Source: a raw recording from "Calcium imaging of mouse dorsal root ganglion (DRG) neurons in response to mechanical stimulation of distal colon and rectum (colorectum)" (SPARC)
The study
Colorectum, spinal nerves and attached T12 to S1 DRGs were kept ex vivo in 32–34°C Krebs solution. Ganglia were imaged during distension, mucosal shear (20–30 ml/min flow) and later chemical stimuli, to characterise colorectal afferents' chemosensitivity and map where they lie.

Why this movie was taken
It is one of many routine recordings, not chosen for its content. It shows the L6 DRG of a male mouse, 18 weeks, zymosan group (treatment not explained); the file name indicates mucosal shear. VGLUT2 sensory neurons express GCaMP6f (brighter when calcium rises); only a small share of a ganglion's neurons serve the colon. Top: widefield fluorescence, reduced in size. Bottom: the same field aligned, showing local rise over baseline relative to surroundings (black none, white 5%), lightly smoothed; it hides field-wide changes, and focus shifts, movement or debris can light it up. Rings or crescents during shifts are probably dust. 175 frames, about 0–35 s (timing inferred from other recordings of this mouse); one frame in 12 kept, so brief events may be missed. Stimulus onset and scale are not recorded.

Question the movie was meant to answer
Do any neurons in this ganglion change calcium during colorectal mucosal shear, and if so, which, when and where?

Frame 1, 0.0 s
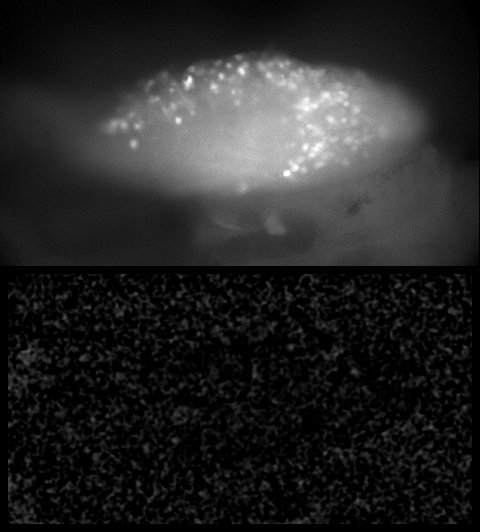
The L6 ganglion holds the cell bodies of sensory neurons, whose single axons split into one branch toward the periphery and one toward the spinal cord. A small share of these neurons end in the colorectum. Flow across the mucosa should deform sensitive endings there, opening mechanically gated channels and firing spikes that travel up the nerve. When spikes invade the cell body, voltage-gated calcium channels open and GCaMP6f brightens, typically within a fraction of a second and fading over about a second or more. The soma therefore reports what its distant ending senses, and shear tests which cells do so.

Labelled VGLUT2 somata show as round spots packed along one margin and in a dense group toward one end of the ganglion, while the hazy middle is probably axon bundles plus out-of-focus cells. Steady brightness differences between somata reflect indicator level, depth and resting calcium, so the brightest cells are not necessarily active.

The ganglion looks quiet now: the local-rise map holds only fine speckle, inside and outside the tissue alike, with no soma-sized spot standing clear of it. This suggests no strong local calcium rise at the start, though whether flow has begun is unknown.

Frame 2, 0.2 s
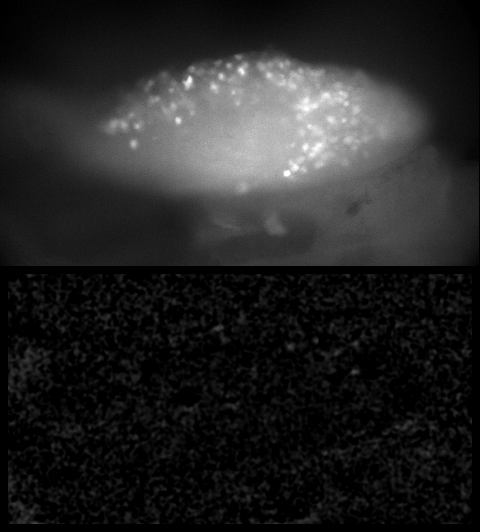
The ganglion's neurons remain essentially at rest over this fifth of a second. The labelled somata keep the same relative brightness, and none shows a sustained, cell-sized calcium rise. A few faint flecks appear along the soma-rich margin and in the dense group, barely above the speckle. They could be the first trace of GCaMP6f brightening in a few cells, but a slight shift or refocusing of bright somata would leave similar marks at their edges, and several lie where such cells are packed. A real response to a burst of spikes should grow or persist over the next few frames, because GCaMP6f fades more slowly than this interval.

The silence does not yet tell us about shear sensitivity: flow may not have started, and few neurons here are expected to supply the colorectum. In earlier work on this preparation even a single spike usually raised somatic GCaMP6f by more than 3% for one to two seconds [PMC6513768], so an in-focus cell that had just fired should show, while deep or defocused cells could still be missed.

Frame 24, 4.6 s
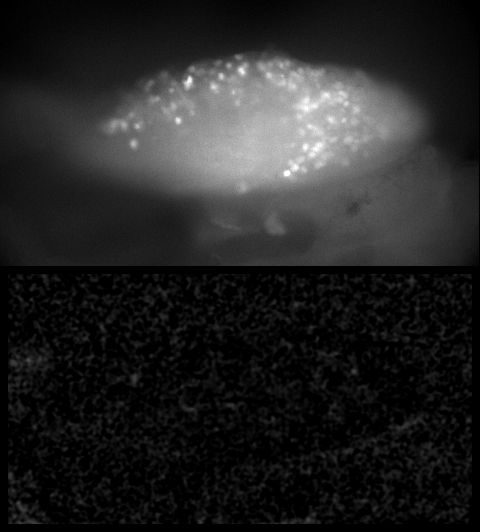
The ganglion stays close to rest for these four and a half seconds: no labelled neuron develops a clear, soma-sized calcium rise. Most of the faint flecks noted at 0.2 s along the margin and in the dense group fade or flicker without growing, as noise or slight tissue movement would, so they give no good evidence of the start of a response.

Two tiny spots last longer. One, within the dense group, recurs in the same place throughout and slowly weakens. The other, on the soma-rich margin near the dense group, builds from about 2.2 s to 3.8 s and is lost again by 4.4 s. A few spikes in a poorly focused cell could produce the second, but both stay very weak, and a small focus or alignment offset at a bright soma would look similar, so neither is a convincing responder.

If flow is already on, it has not driven clear firing in the visible cells; if it is not, this is their quiet baseline.

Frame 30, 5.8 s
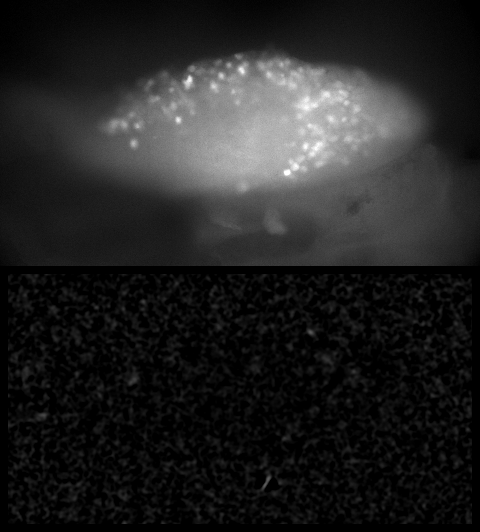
The neurons still show no convincing response, but flow across the mucosa has probably just begun. At 5.8 s the whole field dims in a single step, by about 2% over the ganglion and proportionally more in dark background, so this is stray light and not calcium. In two distension recordings of the same ganglion similar light steps bracket stimulus-length epochs, including four of about five seconds, so the step here probably marks the stimulus switching on. The tissue jolts in the same frame, and a sharp streak appears outside the ganglion at the edge of a tissue fragment, as flow tugging on the preparation would produce.

A small, weak spot on the soma-rich margin near the dense group, seen earlier and lost by 4.4 s, returns at about 4.8 s and holds through 5.8 s. Slow or repeated firing could do this, yet it barely grows, is small for a soma and precedes the step, so an edge offset at a bright cell remains possible.

A second faint spot, near the somata at the sparser end, and the trace in the dense group are weak and steady. Neither behaves like a burst.

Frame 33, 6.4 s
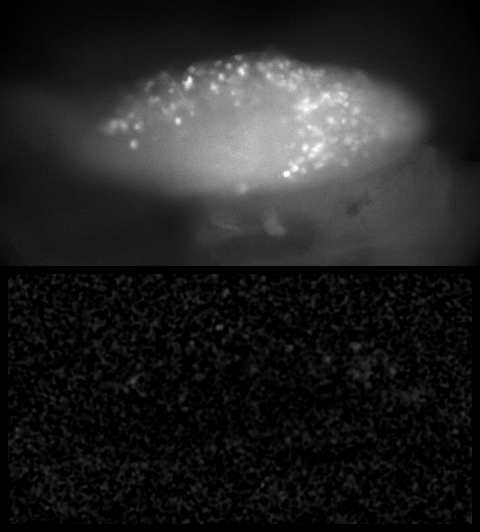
The ganglion is moving slightly, and its neurons still give no clear sign of firing. The marginal spot that returned before 5.8 s holds through 6.0 s, dims at 6.2 s and is lost in the noise by 6.4 s. GCaMP6f could fade this way after a few spikes, but the movement streak outside the ganglion disappears over the same frames while the somata shift by a small amount. That shared timing makes displacement of a bright cell's edge the likelier cause and weakens the earlier case for slow or repeated firing.

As the tissue shifts, a weak, diffuse rise spreads across several somata in the dense group. A single active cell should brighten as one compact spot, so most of this probably reflects a focus change. Within it, a small spot at the group's upper outer edge is just beginning to stand out and could be a cell starting to fire. The faint spot near the sparser end persists without growing. The movement began with the dimming of the field at 5.8 s, so the start of flow is its most likely cause.

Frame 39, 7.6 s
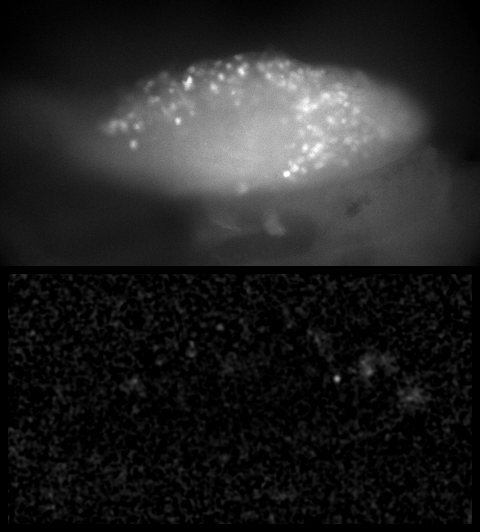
One neuron in the dense group now gives the best candidate calcium response so far, about 1.6 s after the probable start of flow. It is absent at 7.2 s and rises by about 3% at 7.4 s and 5% at 7.6 s, as a compact, soma-sized spot with no matching fade beside it. In earlier work on this preparation one spike usually added at least 3% [PMC6513768], so one or a few spikes could account for this, whereas a focus change would usually affect neighbouring somata too. Two points on the rise are still few.

The diffuse rise at 6.4 s has become two broad patches, one among the outer somata of the dense group and one in the hazy tip beyond it. They strengthen until about 7.2–7.4 s while the sharp somata blur slightly, so refocusing is the better explanation.

A spot at the group's upper outer edge peaks at 6.6–6.8 s and is nearly lost by 7.4 s. It is compact, with no matching loss beside it, so a brief burst in a deeper neuron is plausible, beginning within a second of flow onset.

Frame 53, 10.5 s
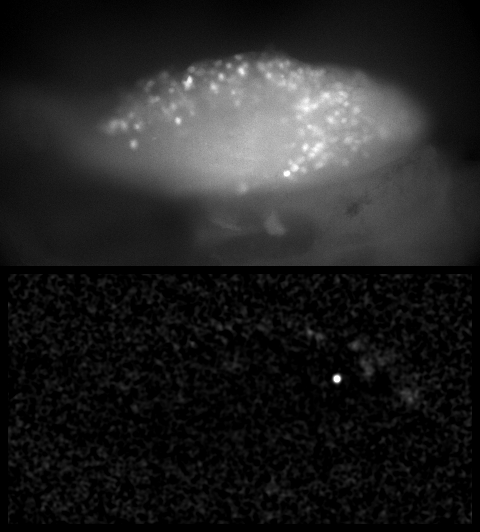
One neuron in the dense group is now almost certainly active, which confirms the candidate from 7.6 s. Its calcium climbs in steps: after the first rise it slips slightly until 8.0 s, jumps to about 10% at 8.2–8.4 s, sags, then climbs again from 9.3 s to reach about 15% by 10.5 s. Each step suggests one or a few spikes adding calcium before the last load has cleared, as GCaMP6f does in these somata once firing exceeds about 0.5 Hz [PMC6513768]. The cell is therefore still firing, with calcium entering through voltage-gated channels faster than pumps and mitochondria clear it; release from internal stores could add to this. The map reaches its 5% ceiling from about 9.5 s and hides this continued climb.

The diffuse patches nearby hold or weaken while this cell brightens, so a shared focus change cannot explain it. The outer-edge cell brightens weakly again around 8.9 s and once more from 10.5 s, in the same place as before, which makes repeated firing there likelier. A sustained responder that starts soon after the probable onset of flow suits a slowly adapting colorectal afferent, although spontaneous firing remains possible.

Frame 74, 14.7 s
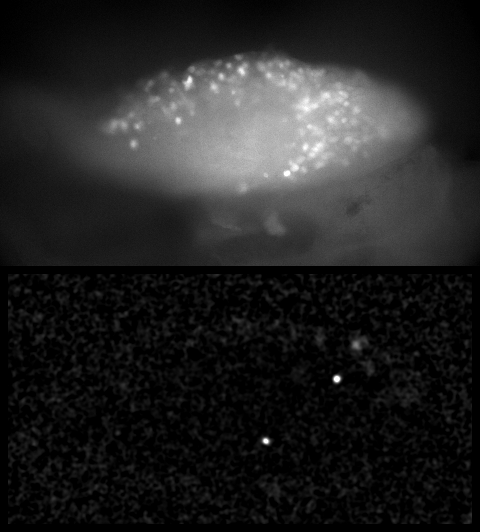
A second neuron has begun firing while the first stays active. By 14.5 s a compact spot has appeared at the ganglion's lower edge, just beyond the last bright somata of the dense group, where nothing showed at 14.1 s, and it is near its peak within about 0.2 s. It is also newly visible in the raw fluorescence, so a dim, previously unseen cell has probably taken up calcium during a rapid spike burst, faster than the first cell's stepped climb. A fluorescent particle drifting in remains possible; staying in place and then decaying smoothly would support a neuron.

The first neuron stays at the map's ceiling, but its raw signal shows more: calcium peaks near 16% at about 11.3–11.5 s and then eases to about 11–14%, so its firing has probably begun to adapt without stopping.

The outer-edge cell brightens again at about 11.3 and 14.1–14.3 s and dims between. Each rise is a compact spot in the same place, with no matching loss beside it, while the broad patch near it wanes, so this is probably a third active neuron, somewhat deeper and blurred, firing in repeated bouts. All three became active only after the probable onset of flow, with staggered starts that could reflect different thresholds.

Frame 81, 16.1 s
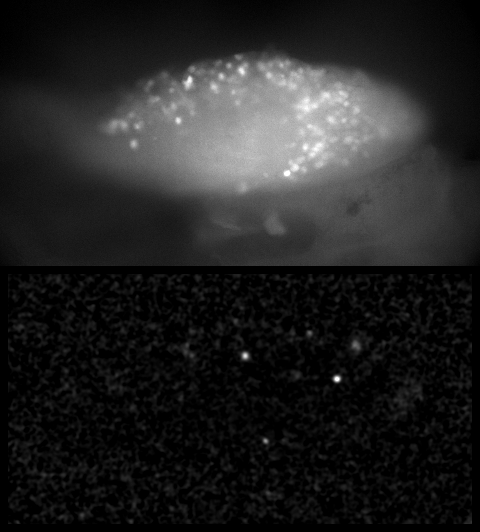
The second neuron has stopped firing or slowed sharply, and the cell called third here has probably begun. The cell at the lower edge fades smoothly and without moving, from near the map's ceiling at 14.7 s to under half of that by 16.1 s. Its decay time is about 1.8 s, close to how GCaMP6f falls in these somata once a short burst ends and pumps clear the calcium, so a drifting particle is now unlikely.

The third cell lies at the inner side of the soma-rich margin, facing the hazy middle. Its compact spot is faint at 15.3 s, clear by 15.7 s and brighter at 16.1 s, a ramp that suggests accumulating spikes, though its peak is not yet seen. The first neuron remains active but its raw signal has dropped to roughly 8–11%, from about 14% at 14.5 s, so its firing has probably slowed.

The outer-edge neuron brightens once more at 15.5–15.7 s, another repeat in the same place. Cells far apart rise and fall at different moments, which argues against shared movement. Brief and sustained signals could reflect rapidly and slowly adapting endings, or different intrinsic excitability.

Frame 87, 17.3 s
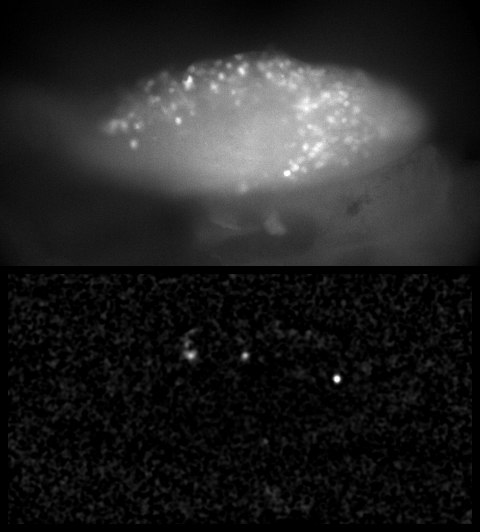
A further neuron has very probably joined in, beside the brightest soma in the margin. Its signal grows from about 16.1 s to 16.9 s and then holds. On the map it looks hooked, because the bright neighbour's high baseline masks part of it, but in the raw fluorescence the gain is a single round, soma-sized spot with no matching loss. Other bright somata show no such change, as a shift would require. A cell lying against or beneath the brightest one has therefore taken up calcium.

The third neuron peaks around 16.1–16.3 s, dips, partly recovers near 17.0 s and remains clear at 17.3 s, as if a second small group of spikes followed the first. The second neuron fades almost to background, completing the decay expected after a brief burst. The first keeps its calcium raised by about 8–11%, below its peak near 16%, so it has adapted only partly.

The outer-edge neuron fades as the new signal appears, and the tip patch wanes too, but neither sits close enough to create it. Four neurons have now been active at staggered times, and a fifth is joining them.

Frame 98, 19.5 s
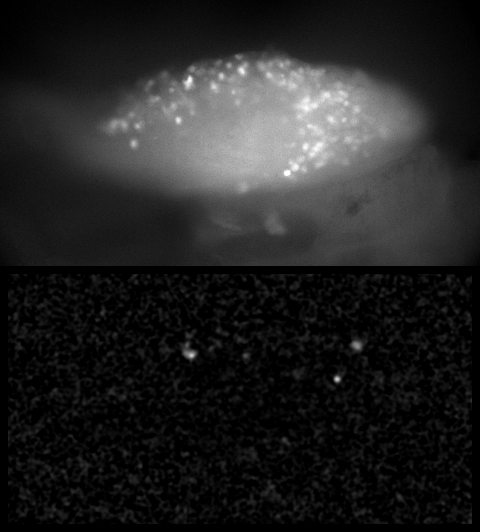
The first neuron's calcium is falling further, so its firing has probably slowed and clearance now outpaces entry. Its raw signal recovers to nearly 13% at 17.9 s, then drops to about 6% by 19.5 s, apart from a small recovery at 19.1 s. This drop is irregular, unlike the second neuron's smooth decay, which suggests tapering with a few remaining spikes instead of an abrupt stop. The field has not returned to its earlier brightness, so flow is probably still on; adaptation of the ending, spike fatigue or weakening flow could each cause the decline.

The third neuron fades to a faint trace by about 18.5 s, completing its main rise and fall in roughly three seconds, and flickers weakly at 19.1–19.3 s.

The outer-edge neuron, counted here as the fourth, lies at the upper outer edge of the dense group and fires again. Its broad spot appears at 18.1 s, nearly disappears by 18.9 s, then returns stronger at 19.5 s, in the same place as its earlier bouts. Its breadth suggests a deeper soma blurred by tissue. The fifth, beside the brightest marginal soma, keeps its calcium high, only slightly below its peak, as continued firing would allow.

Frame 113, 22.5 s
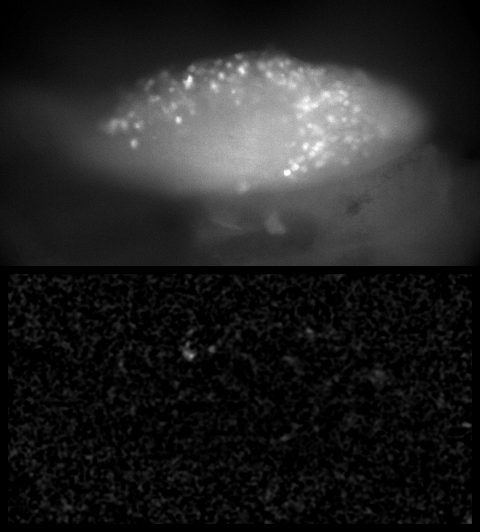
The dense group is nearing rest as the first neuron's calcium falls almost to background, about 15 seconds after its rise began. Its fall is uneven: the spot is strong at 20.1 s, weak at 20.9 s, bright again at 21.5 s and barely detectable by 22.5 s, when the soma is still about 2% above its quiet level. Intermittent spikes or short bursts, each followed by clearance, would fit a cell whose firing has become sparse instead of stopping.

The fourth neuron peaks at about 20.0 s, dips at 20.7 s, peaks again near 21.1–21.3 s, then fades out by 22.5 s. These are two more bouts at the same soma, a pattern it has kept up since shortly after the probable onset of flow. It ends with the first, which could mean that the mechanical drive weakened for a time, though the two cells' peaks do not match and chance is possible.

The fifth neuron, beside the brightest marginal soma, declines slowly, as gradual loss of firing would produce. A small faint spot farther along has built up since about 19–21 s; it follows the slow drift of the tissue and is not a convincing responder.

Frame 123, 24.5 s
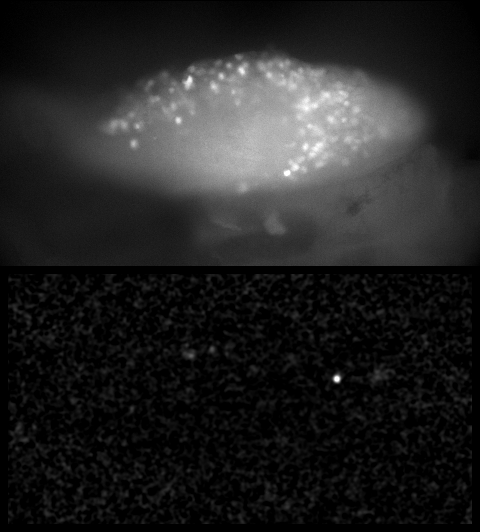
The first neuron in the dense group is firing again in separate bouts, at exactly the same soma. It is nearly silent at 22.5 s, clear by 22.9 s and high at 23.3–23.5 s. It then dims at 23.9 s and climbs to its brightest of this interval by 24.5 s, with raw rises of about 10% each time. Each climb suggests a spike burst bringing in calcium through voltage-gated channels, and the dip between them a pause in which clearance wins. The uneven fall at 20–22 s was therefore probably burst firing with pauses.

The fourth neuron does not return with it, so the two cells are not driven in lockstep even though flow is probably still on. Repeated bursts could reflect fluctuating force at a mucosal ending or the neuron's own rhythmic excitability. Neighbouring somata stay quiet, arguing against refocusing. The broad patch toward the tip follows slow tissue drift and is not evidence of firing. The fifth neuron, beside the brightest marginal soma, weakens with small rebounds, as a cell firing more sparsely would.

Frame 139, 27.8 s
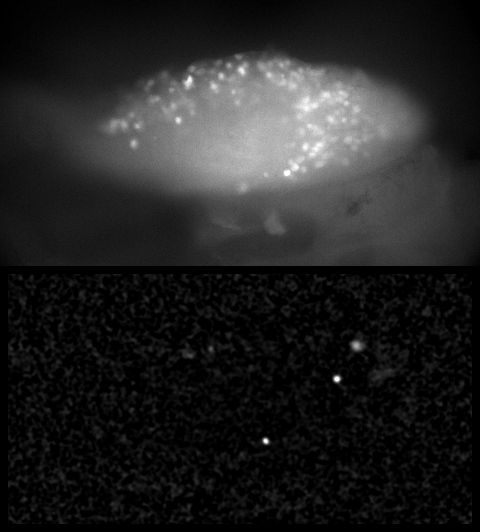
The second neuron, at the ganglion's lower edge, has fired another brief burst while the first keeps its calcium high. The second cell is silent at 26.8 s, high at 27.2 s, peaks at about 27.4 s and is slightly dimmer at 27.8 s, when its soma is also visible in the raw fluorescence. The same fast rise in the same place, about 12.5 s after its first transient and to the same height, all but rules out a drifting particle and shows a cell that fires in short bursts from a quiet baseline.

The first neuron dips slightly around 25–26 s and recovers, so spikes probably continue with less distinct pauses than before. The fourth neuron, at the dense group's upper outer edge, flickers at 25.5 s and then climbs from 27.4 s to a clear spot at 27.8 s, another bout at the soma that has fired repeatedly since soon after the probable onset of flow. The fifth, beside the brightest marginal soma, shows a small rise at about 26.8–27.0 s.

The third neuron stays silent. Such unsynchronised bursts could reflect separate endings under fluctuating shear or intrinsic excitability; zymosan sensitisation is only a guess.

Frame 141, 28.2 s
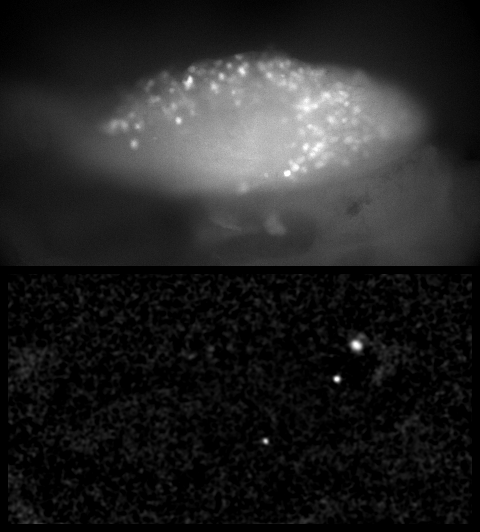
The fourth neuron, at the dense group's upper outer edge, is now firing its strongest bout. Its calcium climbs through 28.0 s and nears the map's ceiling by 28.2 s as a round, soma-sized spot, stronger than any of its earlier rises. That growth over about 0.8 s fits repeated spikes adding calcium faster than pumps remove it. A faint lobe beside it could be scattered light or a weakly active neighbour.

The second neuron fades in place over the same interval, which fits clearance after its brief burst, as after its first transient. The first stays high but slightly weaker, perhaps firing a little more slowly. These opposing changes argue against refocusing.

At 28.0 s the whole field brightens in one step, by about 2% over the ganglion, reversing the dimming seen at 5.8 s, and the tissue shifts again. If the first step marked flow switching on, this one probably marks it switching off after about 22 seconds. The faint haze outside the ganglion belongs to that change in light. The fourth neuron's rise began before the step, so it did not start as a response to flow stopping.

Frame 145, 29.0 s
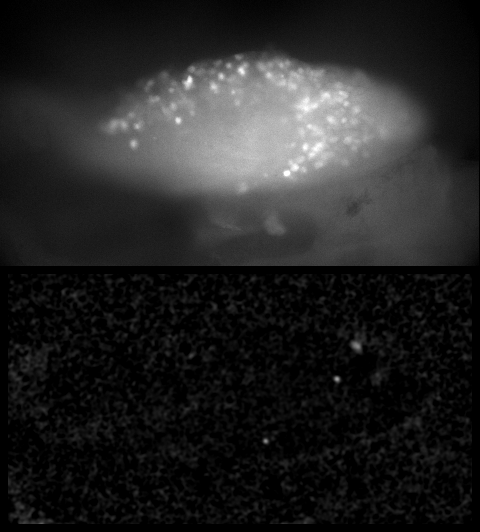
Three active neurons are now losing calcium within a second of the probable end of flow, so clearance by pumps and mitochondria outpaces entry in each. They do not fall in step. The fourth, at the dense group's upper outer edge, stays high at 28.4 s, then dims steadily from 28.6 s. The first holds until about 28.6 s and weakens clearly only by 29.0 s, while the second continues a decline begun before flow probably stopped. A single refocusing or baseline step would tend to dim them together.

The fourth neuron's smooth rise and fall looks like a short burst. The second is down to about two fifths of its peak, with the same fall as after its first burst and a decay time near 1.9 s, so the two bursts probably carried similar numbers of spikes. The first neuron's loss of calcium soon after the step is what withdrawal of a mechanical drive would produce, although it has paused and recovered before, so this may be another gap between bouts.

The fifth neuron, beside the brightest marginal soma, rises weakly at 28.4–28.8 s and is fading by 29.0 s, a small event too near the jolt at 28.0 s to interpret alone.

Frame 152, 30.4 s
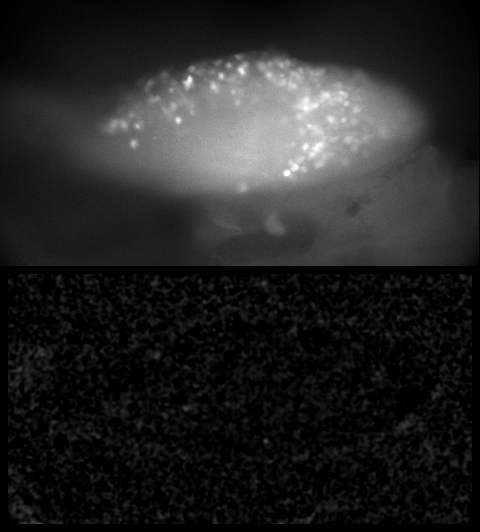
The dense group falls silent as the first and fourth neurons stop firing, or nearly so, and clear their calcium within about two and a half seconds of the probable end of flow. The first dims through 29.4 s and is barely detectable by 29.8 s, without the rebounds that broke up its fall at 20–22 s, so this looks like a cleaner end to a bout. The fourth is only a faint trace by 29.8 s and close to background by 30.4 s.

The second neuron remains just detectable at 30.4 s, about three seconds after its peak, with a tail like the one after its first burst. Both of its bursts therefore clear at the same pace.

The first and fourth also quietened together near 22.5 s, while flow was probably still on, and the first soon resumed. This time their quiet follows the change in light that probably marks flow stopping, so loss of the mechanical drive is a better explanation, although two cells and one such ending cannot prove it. A small dark patch developing near the fourth suggests slight displacement, which may have hastened its apparent loss.

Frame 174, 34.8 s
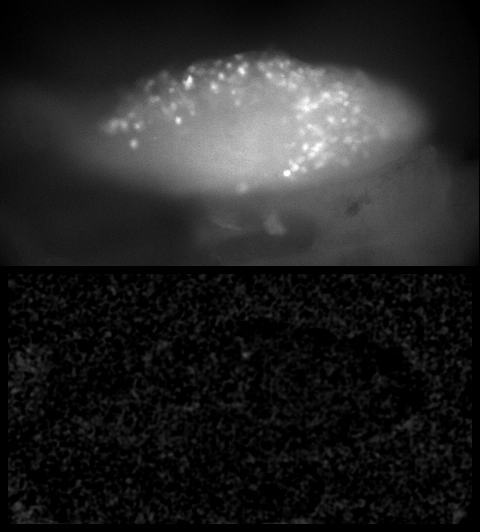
Most of the responders stay quiet as the recording ends, well after flow has probably stopped. The second neuron's trace is gone by about 31.6 s, completing its clearance, and the first and fourth do not fire visibly again.

The fifth neuron, on the inner side of the brightest marginal soma, is the exception. Its spot is faint at 31.8 s, clearest at 32.6–33.4 s, weaker at 34.0 s and gone by 34.8 s, a rise and decay that looks like a short burst. It is again a compact gain in raw fluorescence at about the same place, and other bright somata do not change with it, so displacement is unlikely. If flow has stopped, this cell can fire without it. Another faint spot at 34.0–34.8 s lies exactly where the third neuron was active; a few spikes there are possible, but it barely clears the noise. A dark arc deepening along the dense group's outer edge suggests slow movement or refocusing, which could hide weak activity there.

Overall, a few neurons showed separate, mostly unsynchronised bouts while most stayed silent, as sparse colorectal afferents would. The first and fourth were active mainly between the two light steps, which favours shear, but the unlogged flow leaves spontaneous firing possible for any one cell.

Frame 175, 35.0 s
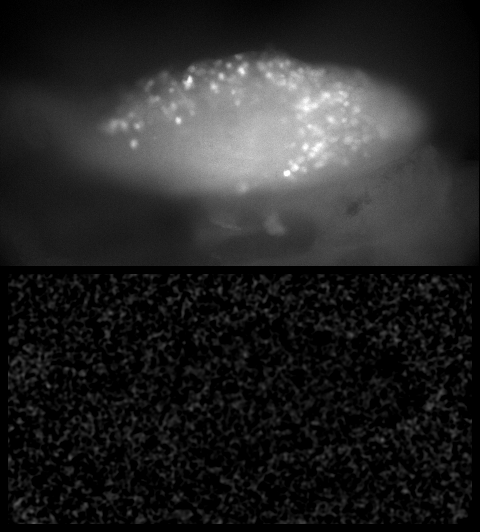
The ganglion ends close to rest: over this last fifth of a second no labelled neuron shows a clear, soma-sized calcium rise. The faint spot at the third neuron's place, barely above noise at 34.8 s, is slightly weaker and almost lost in the speckle, so at most a few late spikes occurred there. The speckle is slightly stronger inside and outside the tissue alike, which is noise rather than calcium.

The quiet of the first and fourth neurons has now lasted more than four seconds. Their pumps have cleared the earlier load, and any remaining firing must be too sparse to lift GCaMP6f visibly, although the darkened outer edge of the dense group could still mask weak signals there. Flow has probably been off since the field brightened at 28.0 s, and loss of that drive is the simplest reason for their silence; adaptation of their endings or a pause in spontaneous firing would look the same.

